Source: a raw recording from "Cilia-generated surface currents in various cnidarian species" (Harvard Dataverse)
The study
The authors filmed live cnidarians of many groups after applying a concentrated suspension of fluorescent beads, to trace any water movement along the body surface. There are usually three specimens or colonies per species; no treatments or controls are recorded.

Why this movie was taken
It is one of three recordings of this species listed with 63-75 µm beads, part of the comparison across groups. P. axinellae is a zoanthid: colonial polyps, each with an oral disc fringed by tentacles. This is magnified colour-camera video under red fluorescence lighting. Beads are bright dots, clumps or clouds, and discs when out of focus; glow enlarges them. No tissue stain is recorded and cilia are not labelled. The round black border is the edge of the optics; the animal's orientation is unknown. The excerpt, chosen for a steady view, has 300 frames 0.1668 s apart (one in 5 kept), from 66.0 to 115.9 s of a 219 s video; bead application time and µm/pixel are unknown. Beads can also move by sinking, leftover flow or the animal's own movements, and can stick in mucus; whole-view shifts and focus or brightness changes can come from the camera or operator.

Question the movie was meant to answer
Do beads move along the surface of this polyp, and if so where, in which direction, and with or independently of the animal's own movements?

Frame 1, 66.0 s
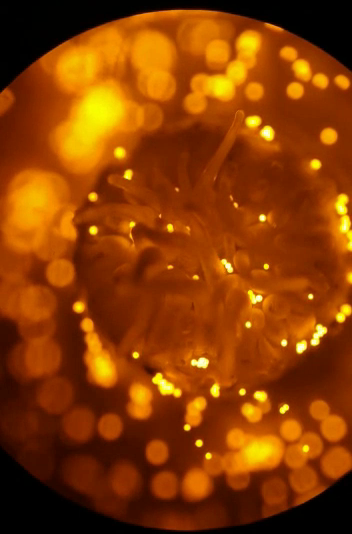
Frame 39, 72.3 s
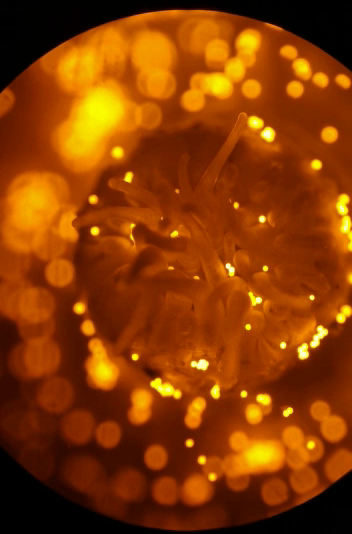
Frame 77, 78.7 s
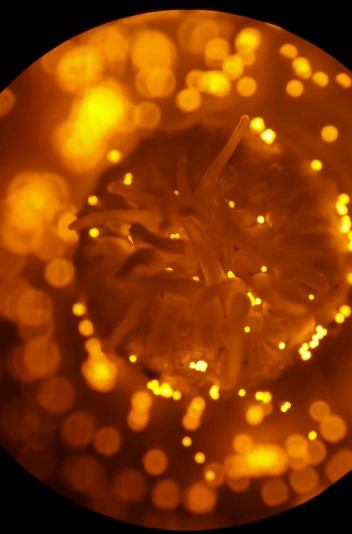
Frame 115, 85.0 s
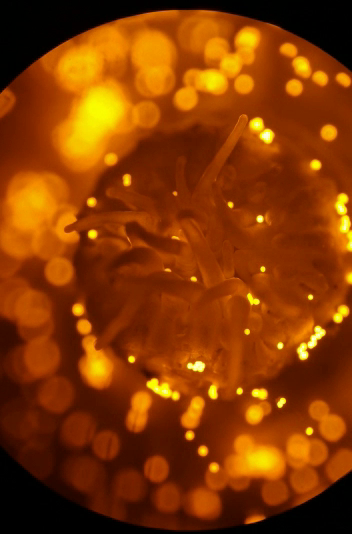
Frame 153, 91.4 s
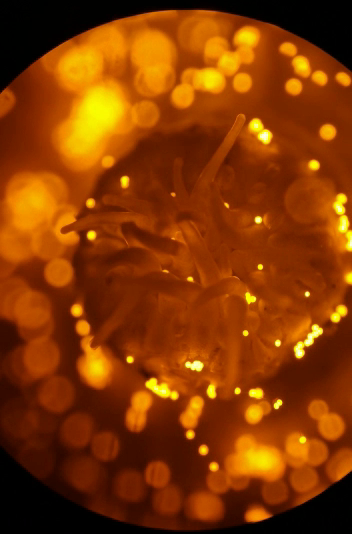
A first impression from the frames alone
The gap in the bead file stretches quickly, then slowly shortens to its starting length. By rough readings, the outer gap grows from about 30 to 39 close-up pixels by 74.5 s, stays near that through about 89 s, then shortens to about 29 by the end. The inner gap changes much less. The notes describe the stretching but not the recovery. Fast extension and slow return to the original length would fit a viscoelastic mucus thread linking the outer beads, which would be indirect evidence of otherwise invisible mucus. Reversing shear or a change in depth could also restore the spacing by chance. The return does not follow the swings: the gap keeps shortening through both outward and inward motion after about 89 s.

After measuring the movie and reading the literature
Drifting beads spread apart, then close up again
Two beads beside one zoanthid polyp moved 28% further apart and then closed up to slightly less than their first spacing, but the timing does not match a simple elastic mucus recoil and the beads also changed depth, so the true spacing is unknown.

What could not be tested comes first: true three-dimensional spacing, water speed at the beads' depth, and presence of mucus.

Beyond the rim of this zoanthid polyp, three small beads lie in a line and move in and out together. The first reader saw the outer spacing open quickly and close slowly, and asked whether a hidden elastic mucus thread joins the outer two.

The spacing change is real, in one pair of one file. The outer gap rises from 15.9 to 20.4 px by 76.7 s, stays near 20 px until about 90 s and falls to 15.2 px by 115.9 s, with about 0.04 px noise; the inner gap varies by less than a tenth. The 'starting length' is a product of excerpting: at frame 1 the gap was already growing at 1.8 px/s, and at the end it was below its first value and still shrinking.

The timing does not suit simple elastic recoil, which should be fastest on release. Shortening is almost nil for 15 s, fastest at 101 s, then slows. An exponential leaves 0.48 px rms error, a sigmoid 0.08 px. A thread held taut by slowly fading flow is not excluded.

Projection could have produced part or all of the change. The outer bead goes out of focus and returns as the gap opens and closes (r=0.93 after frame 60), so depth changes and the image gap is not a length. Passive carriage by swinging water is my preferred reading, at about 0.6. The file swings with a 23-25 s period; a rim pair (23 s) and a separate bead (27-30 s) also swing.

Several measurements go against it. Only those 2 of 17 objects outside the file swing clearly; only 2 of 45 pairs not using the file widen and narrow by >8%; some spacings do not follow the gap or run opposite; one fixed shear gradient does not fit (r=0.01). Among clean isolated pairs such widening is rare and smaller: 0 of 20 here, 2 of 96 and 1 of 24 in specimens 2 and 3. I had first thought it common; that census was contaminated by tracking swaps.

At about 69 s the file hopped outward, the outer bead partly delayed and the neighbouring disc a frame later, with no comparable hop elsewhere. A shared strand or a local jet could do this. That event, not the gap recovery, would justify staining for mucus.

No comparable free file was seen in specimens 2 and 3. The source paper reports no surface flow in Parazoanthus. The nearest known work I opened shows invisible mucus joining particles in a cold-water coral. Elasticity here is not shown.

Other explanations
1. Elastic or viscoelastic mucus thread between the outer beads, about 0.12. For: the file hops together at 69 s with a one-frame lag outward; a 28% change is unusual among clean pairs. Against: simple recoil should be fastest at release, but the return peaks 25 s later and has no fixed end length. A free exponential fits poorly (rms 0.48 px; 0.91 px forced to the starting length), a sigmoid well (0.08 px). A thread held taut by slowly fading flow could be sigmoid, so threads in general are not excluded.
2. Link of nearly fixed length tilting in depth, about 0.15. For: the defocus-gap correlation; the outer bead's blur changes more than the middle bead's. Against: 20.4 to 15.2 px needs about 13.6 px of extra depth difference, and blur was not calibrated to depth.
3. Another cause of local motion (small jet, swimming animal, polyp movement), about 0.1. The sudden hop allows it; untested.
4. Tracking or blur error, about 0.02. Noise is 0.04 px and the same tracker gives steady inner spacing.
5. Camera shift or splice, about 0.01. No common step in other objects.

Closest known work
Nearest opened: PMC4740404. Lophelia pertusa binds particles into mucus strings whose connecting mucus was invisible even by digital holography; strings are stretched and aligned by flow. Same: particles apparently joined by unseen mucus beside a polyp. Differs: another species; no stretch-and-recovery measurement in the passages read. Left as new: only the time course of one bead gap.
PMC13111671 (opened): the source study; no surface current in Parazoanthus; spacing between beads not treated in the passages read.
PMC9060506 (opened): disks on elastic mucus strands in cystic fibrosis pig airways recoil abruptly, and a disulphide-reducing agent largely abolishes it. Same: elasticity inferred from particle motion. Differs: abrupt return with a chemical test; here slow, late and untested.
PMC13585127 (not opened; opening seen): mucin solutions form highly extensible filaments; not a live polyp.

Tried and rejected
Whole-view shift as the cause of the swing or hop: rejected. Constant-gradient shear: rejected after frame 60 (r=0.01). Simple exponential recoil: poor fit. First pair census: withdrawn after the stricter one gave far fewer cases. 'All nearby beads swing alike': rejected, 2 of 17. Dense optical flow for the hop: unreliable at edges and dark areas. Defocus-to-depth calibration: not possible.

